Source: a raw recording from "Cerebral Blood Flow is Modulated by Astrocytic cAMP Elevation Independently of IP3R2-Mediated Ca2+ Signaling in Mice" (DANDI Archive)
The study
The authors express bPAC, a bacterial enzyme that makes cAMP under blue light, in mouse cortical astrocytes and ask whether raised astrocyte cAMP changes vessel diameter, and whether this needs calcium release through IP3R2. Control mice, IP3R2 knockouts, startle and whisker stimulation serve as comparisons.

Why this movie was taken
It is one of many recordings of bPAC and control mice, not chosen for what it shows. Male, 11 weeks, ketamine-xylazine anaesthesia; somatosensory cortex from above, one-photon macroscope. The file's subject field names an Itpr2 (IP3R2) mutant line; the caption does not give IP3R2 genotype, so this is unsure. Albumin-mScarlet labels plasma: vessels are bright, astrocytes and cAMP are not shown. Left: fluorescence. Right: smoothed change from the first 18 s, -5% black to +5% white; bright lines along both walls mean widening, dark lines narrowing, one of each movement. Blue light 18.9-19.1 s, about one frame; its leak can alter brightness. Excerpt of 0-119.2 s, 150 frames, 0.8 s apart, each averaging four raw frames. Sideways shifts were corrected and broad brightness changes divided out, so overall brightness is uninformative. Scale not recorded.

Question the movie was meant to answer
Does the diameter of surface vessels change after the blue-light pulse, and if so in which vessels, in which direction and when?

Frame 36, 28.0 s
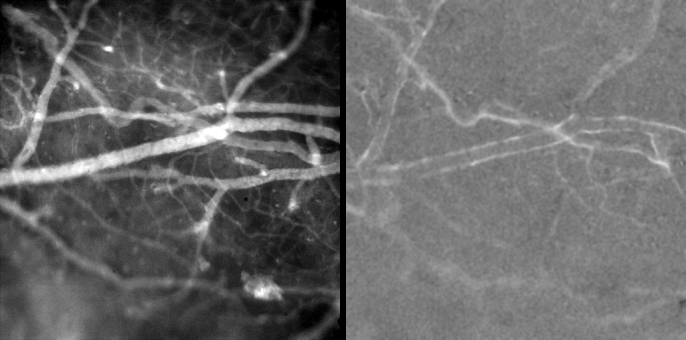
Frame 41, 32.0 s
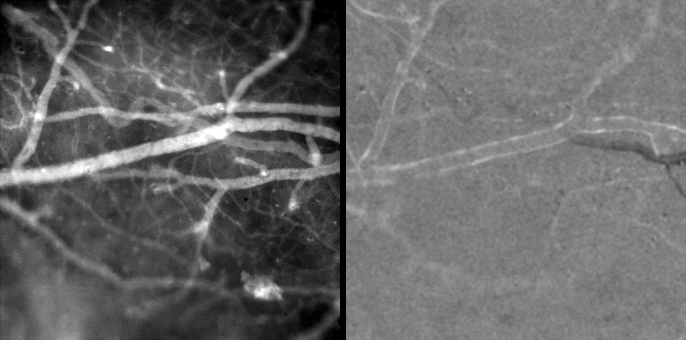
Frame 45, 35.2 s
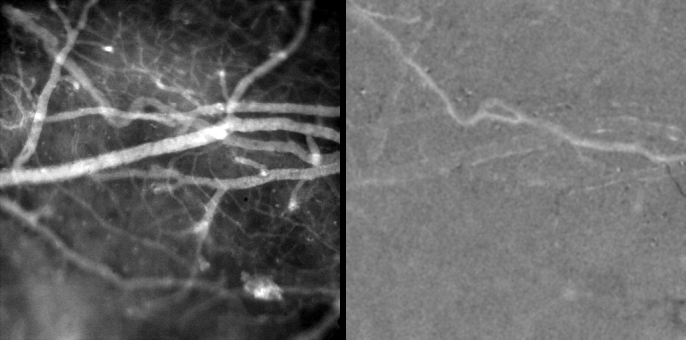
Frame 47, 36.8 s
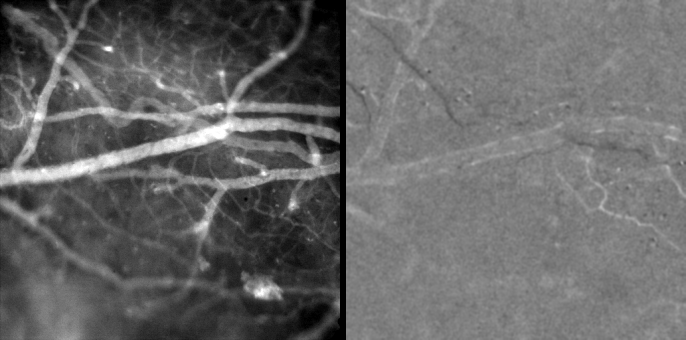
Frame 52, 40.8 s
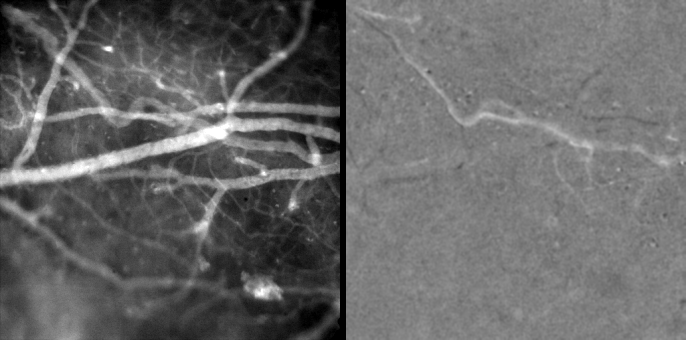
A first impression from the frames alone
Brief dilation followed by a larger, longer constriction after one light pulse. Seen: both walls move outward from about 25 to 37 s (about 3% at 32.0 s), return to rest by 39.2 s, then move inward from 54.4 to 87.2 s (about 6% at 64.8 s). The gap near rest between the phases argues against a simple rebound directly from the dilation. Established: astrocyte signals have been linked to either dilation or constriction elsewhere. Inference: an early relaxing signal and a later constricting one could both follow astrocyte cAMP, with different kinetics. The first widening began at 17.6 s, before light, so part may be spontaneous.

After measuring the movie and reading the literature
One brain artery widens, then narrows, after light
After one flash of blue light meant to raise cAMP in astrocytes, one surface artery of an anaesthetised mouse widened by about 2-3% and, from about 35 s after the flash, narrowed by about 5-6% before recovering; a longer flash gave the same order in the same artery, but neither of the two other fields of mice with the light-driven enzyme clearly did.

The decisive tests, randomly timed sham pulses and repeated pulses on the same artery, cannot be run on these files, and the sequence did not repeat clearly in either of two other fields with bPAC. What follows is limited to one arterial tree.

In that tree a 200 ms blue-light pulse was followed by widening (+2.4% at 25.5-34 s), a return near rest (0.0% at 38.5-47.5 s), narrowing (-5.4% at 63-67 s, 22/22 blocks) and recovery to -0.6% by 100-119 s. Artery identity is inferred from bright smooth walls and shared calibre changes. An automatic count found both phases in 14 of 59 segments of the field, and the reverse order in none. Width was insensitive to focus, gain and background changes of the size tested; vessels taken as veins changed by up to 1.7% in window means, and one drifted by about 1.5%. As the first reader noted, the artery was already oscillating and widening before light.

With a 1 s pulse the same tree widened for longer, fell below baseline later (62.4-66.4 s against 49.6-52.0 s, depending on smoothing) and stayed narrow; 18 of 54 automatic segments show both phases. The longer pulse did not give a deeper narrowing at 63-88 s. Elsewhere the count is 0 of 51, 1 of 58 and, in the control, 0 of 43. Late narrowing alone is commoner in the other bPAC fields (21/51, 24/58) than in the control (6/43), but drift, a falling baseline and a poor control field weaken that comparison.

The cAMP reporter in another mouse peaked at 28.8 s and had nearly gone by 63 s. If this mouse was similar, narrowing falls in the decay of cAMP. One dilating signal with an overshooting recovery is enough; such an undershoot appears in a published model, and dilation then constriction is established for neuronal stimulation. The first reader's argument from the pause is weak, since oscillations overlie it. Two separate signals are neither needed nor excluded.

A spontaneous or systemic constriction is a close rival: the narrowing was stepped and simultaneous over the tree, and another field shows swings of about 4%. Surrogates rarely reached this size, but an 18 s baseline makes them weak. Photodilation is known under this anaesthetic and could give the first phase.

The source paper could not be read, so the late narrowing may already be there. The IP3R2 genotype is unsure, so nothing is claimed about calcium.

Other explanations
1. Spontaneous vasomotion or a systemic change (pressure, breathing, anaesthesia), for the narrowing at least: about 0.35. For: zero lag, stepped onset; oscillation before light; swings of about 4% in rec_16130173; a dip to -5.5% at 104.8 s in the 1 s record; failure in 2 of 2 other bPAC fields. Against: same order twice. Autoregressive surrogates fitted to the 18 s baseline never reached it, and those fitted to the whole rec_16130173 trace reached a 4 s mean of -5.4% in 0.1% of runs; but 18 s cannot describe slow swings, and that trace includes time after light, so this is weak evidence.

2. Direct photodilation without bPAC, first phase: about 0.2. For: blue light dilates arterioles of naive mice under ketamine-xylazine; two control segments showed slight positive widths. Against: 1 of 43 automatic control segments widened ≥1.5%, in a poor field.

3. First reader's two signals from astrocyte cAMP with different kinetics: about 0.1. For: pause near rest, larger second phase. Against: no measurement requires a second signal, and 0 of 2 other fields repeat it clearly.

4. Measurement artefact: about 0.03.

Probabilities overlap across phases and are rough.

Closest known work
Nearest: PMC4933561 (opened by passages): sensory and optogenetic interneuron stimulation in mouse cortex give arteriolar dilation then constriction before return to baseline. Same order; differs in being driven by neurons, in diving arterioles, with constriction sought at 3-13 s and linked to NPY-Y1. What is left as new is only a slower sequence (narrowing about 35-70 s after light) in one surface artery with astrocyte bPAC, and even that may be in the unread source paper.

PMC13138759 (opened by passages): model of post-stimulus undershoot from delayed myogenic adjustment; theory. PMC5290324 (opened by passages): blue light itself dilates arterioles under ketamine-xylazine, not isoflurane. PMC4468581 (opened by passages): ChR2 in astrocytes raises CBF, which returns gradually to baseline; flow, not diameter; no undershoot in passages read. PMC10487464 (opened by passages): astrocyte Ca2+ activation with little arteriole dilation. PMC5544736 (abstract only): Pink Flamindo with a photoactivated cyclase.

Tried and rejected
Drift, focus change, duplicated frames, saturation. Edge-threshold choice.

Projection, averaging and excerpting: averaging four frames (0.8 s) cannot make a change lasting over 30 s, though it hides heartbeat, breathing and lags under 0.8 s. The broad brightness division was tested on the baseline image: ±4 grey levels, ±3% gain, 0.7 px blur or a 3% smooth brightness field alter measured width by ≤0.04%. One-photon images sum over depth; movement of out-of-focus vessels was not modelled. The excerpt leaves an 18 s baseline and stops at 119.2 s, which limits the spontaneous-vasomotion test and hides full recovery in the 1 s record.

A constriction travelling along the tree: best lag 0. Brightness surges of 7-10% in two neighbouring vessels: weakly related to arterial width (r 0.13, -0.29). Weak repeat in rec_16130145, claimed in my first version: withdrawn as a repeat after the automatic count (1/58). Vessel widths in the cAMP movie: too noisy.

